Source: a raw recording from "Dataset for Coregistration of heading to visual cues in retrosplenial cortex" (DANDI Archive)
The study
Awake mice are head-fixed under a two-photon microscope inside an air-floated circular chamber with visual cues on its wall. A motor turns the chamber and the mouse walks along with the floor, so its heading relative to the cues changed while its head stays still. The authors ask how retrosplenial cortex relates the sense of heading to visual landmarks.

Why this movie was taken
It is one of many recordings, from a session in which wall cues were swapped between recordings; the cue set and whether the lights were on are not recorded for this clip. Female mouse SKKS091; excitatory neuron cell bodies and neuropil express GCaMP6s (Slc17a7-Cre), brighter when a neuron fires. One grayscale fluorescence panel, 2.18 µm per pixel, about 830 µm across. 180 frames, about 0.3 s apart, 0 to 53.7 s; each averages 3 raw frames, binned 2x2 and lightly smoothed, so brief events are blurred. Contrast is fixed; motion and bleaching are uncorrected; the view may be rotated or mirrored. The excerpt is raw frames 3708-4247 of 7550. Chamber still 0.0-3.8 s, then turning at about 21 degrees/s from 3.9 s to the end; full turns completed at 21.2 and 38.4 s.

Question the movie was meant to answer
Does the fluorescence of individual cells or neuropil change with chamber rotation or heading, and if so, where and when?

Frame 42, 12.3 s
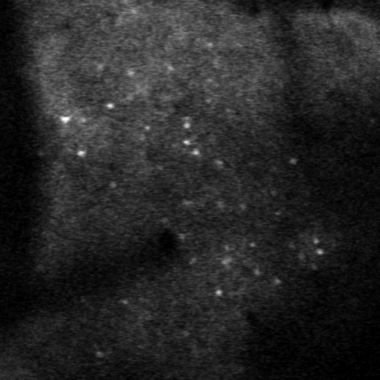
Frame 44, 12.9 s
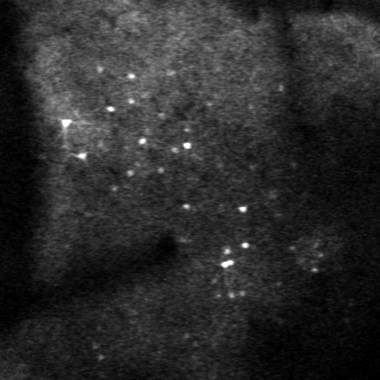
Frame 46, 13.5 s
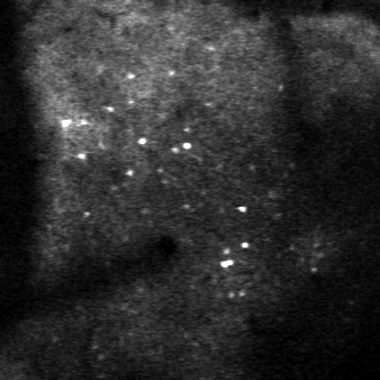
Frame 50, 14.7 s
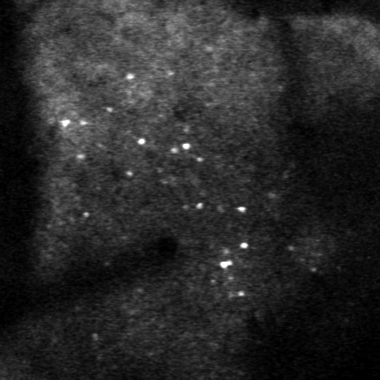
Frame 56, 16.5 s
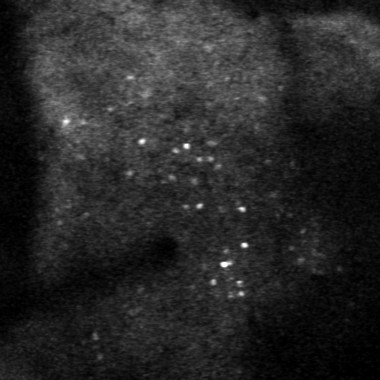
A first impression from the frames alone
After two lurches the field replays the same ordered series of bright neurons, about 33 s apart. Seen: the views at 12.9, 13.5, 14.7, 15.3 and 18.3 s closely match those at 46.2, 46.8, 48.6, 50.4 and 51.9 s. The neuropil-edge neuron with thin processes comes first, then its partner, then cells along the right of the row, then the lower pair at the base of the lower cluster, while the edge cells fade over 5-7 s. The smaller lurch at 36.6 s is followed at 38.1 s by the partner with its processes, but not the main edge cell, as if the path were entered part-way. Inference: the brain probably snaps to a displaced depth and then creeps back over many seconds through the same planes, so slow fades that look like GCaMP6s clearance may be partly mechanical. The alternative is a movement-triggered neuronal sequence. The graded entry after the smaller lurch favours mechanics.

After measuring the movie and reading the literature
Brain jolts precede a repeated order of neurons
In one mouse, three of six sudden jolts of the brain image were followed by the same neurons lighting up in a similar order over about six seconds; the background was back in place within about a second, which favours real activity over slow refocusing but does not prove it.

The cause cannot be settled here: there is no z-stack, structural channel or behaviour video. What can be settled is the pattern. After two displacements of the brain image, at about 12 and 46 s, retrosplenial neurons brighten in nearly the same order over about six seconds. The cell order agrees with rho 0.86 in 60 of 325 spots, and with 0.75 in 58 spots if counting starts only after the image settled; quiet windows show no such agreement. The order recurs more weakly after the main lurch of a second recording of the same field (0.56-0.61). In all, 3 of 6 lurches in this mouse have it. The 36.6 s lurch agrees with one event but not reliably with the other, and two smaller lurches show no visible series.

The first reader proposed that the brain snaps to another depth and creeps back. The snap is supported. Masked background texture, compared with a quiet template from the other recording, drops from about 0.9 to 0.6-0.7 in the lurches of 570, and a characteristic set of cells flashes for under a second. The slow creep is not supported but not excluded. Texture match recovers within about a second and stays at or above its quiet value while the series runs; 94 persistent cells stay bright; spot radius is unchanged.

Several measurements point the other way. The match overshoots quiet and declines slowly. Fine texture is event-specific and fades alongside the cells. Small local shifts recur, neighbouring cells share timing, and previously visible cells dim after two of four lurches. Persistent cells did not dim in the 571 lurch. Published work also shows that image match can vary little across several microns, so my texture measure can miss a small offset.

Heading alone does not explain the series: the intervening lap lacks it and the second recording's event is at a very different heading. In another mouse two lurches share a flash of cells but no later order, so I claim nothing beyond this mouse.

I judge the aftermath mainly neuronal at 60% and substantially mechanical at 33%. Frame averaging cannot create a six-second order, but clipping may flatten the brightest cells, and only 540 of 7,550 raw frames were seen.

The source passages I read correct X-Y motion only and report no movement-locked series. The nearest known result is position-tied retrosplenial sequences during locomotion. What may be new is an order timed from a jolt. Heading analyses of this recording could be checked with several seconds after each lurch removed.

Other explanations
SLOW AXIAL CREEP (first reader), 33% as main cause. For: every strong series follows a lurch, slow overshoot in match, event-specific texture that fades with the cells, small recurring local shifts, neighbours sharing timing, loss of previously visible cells after 2 of 4 lurches tested. Against: match regains at least quiet level while the series runs, persistent cells bright, constant radius, no order after 543's lurches. An offset of a few microns is not excluded.
HEADING, about 5%. The events are 33.3 s apart, close to two turns (34.4 s), at about 77 and 57 degrees. Against: the intervening lap at the same heading gives vector r -0.07 to -0.29 up to 18 s and both cell groups stay near baseline; the 571 event is near -134 degrees. Cues may have changed between recordings, so heading could still gate the response. The 36.6 s lurch was near -139 degrees, so weak replay and different heading are confounded within 570.
ONE BURST, DIFFERENT CALCIUM DECAYS. Fits the early group (32 cells), not the 24 late cells still rising at 3-4 s.
GENERAL AROUSAL OR NEUROPIL SURGE. Present: brightening in 49-75% of masked pixels with almost no absolute darkening. Does not by itself give an order.
PROCESSING. Averaging 3 raw frames can smear a lurch over about 0.3 s, not build a 6 s order; registration and 2x2 binning likewise. Display clipping could flatten the brightest cells and shift their timing slightly. Excerpting matters more: 540 of 7,550 raw frames were seen, so how often lurches lack a series is unknown. Duplicate frames rejected: r at most 0.59 and different pace.

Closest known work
Nearest, opened: PMC5557927 (Mao 2017): retrosplenial neurons fire in reproducible sequences during movement and not stillness. Same: area, two-photon imaging, repeated order. Differs: order tied to treadmill position. What is left as new is only an order timed from a jolt, in 3 of 6 lurches of one mouse.
PMC7438634 (opened): locomotion-facilitated and suppressed retrosplenial neurons; no ordered aftermath in the passages read.
PMC7318612 (opened): axial brain shifts of several microns in running mice mimic activity, corrected with a vessel reference; cell bodies change relatively little over a few microns. It also reports that image match to a cytoplasmic marker changes little with depth (0.81-0.96 over +-5 microns), which weakens my texture test.
PMC10082791 (source; opened): heading tuning, no movement-locked sequence found.
PMC10278990 (not opened; abstract): locomotion raises neuronal calcium in mice on an airlifted platform, somatosensory cortex; no cell order in the abstract.

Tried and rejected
Counting pixels that darken absolutely after the lurch: too few (16-92 of 56,630) because overall brightness rises. Projecting frames on the event-minus-baseline texture axis: follows the cells, but mixes activity and depth and reuses baseline frames; exponential fits hit their bounds for 2 of 3 events. Survival of cells seen before a lurch: mixed, 1.04 at 13.5 s after the first lurch and 1.36 in 571, but 0.58 at 46.8 s and 0.48 at 38.1 s. A strict stable-cell set had only 8 cells; replaced by 94 cells persistent in both recordings, which are not proved inactive in the events.

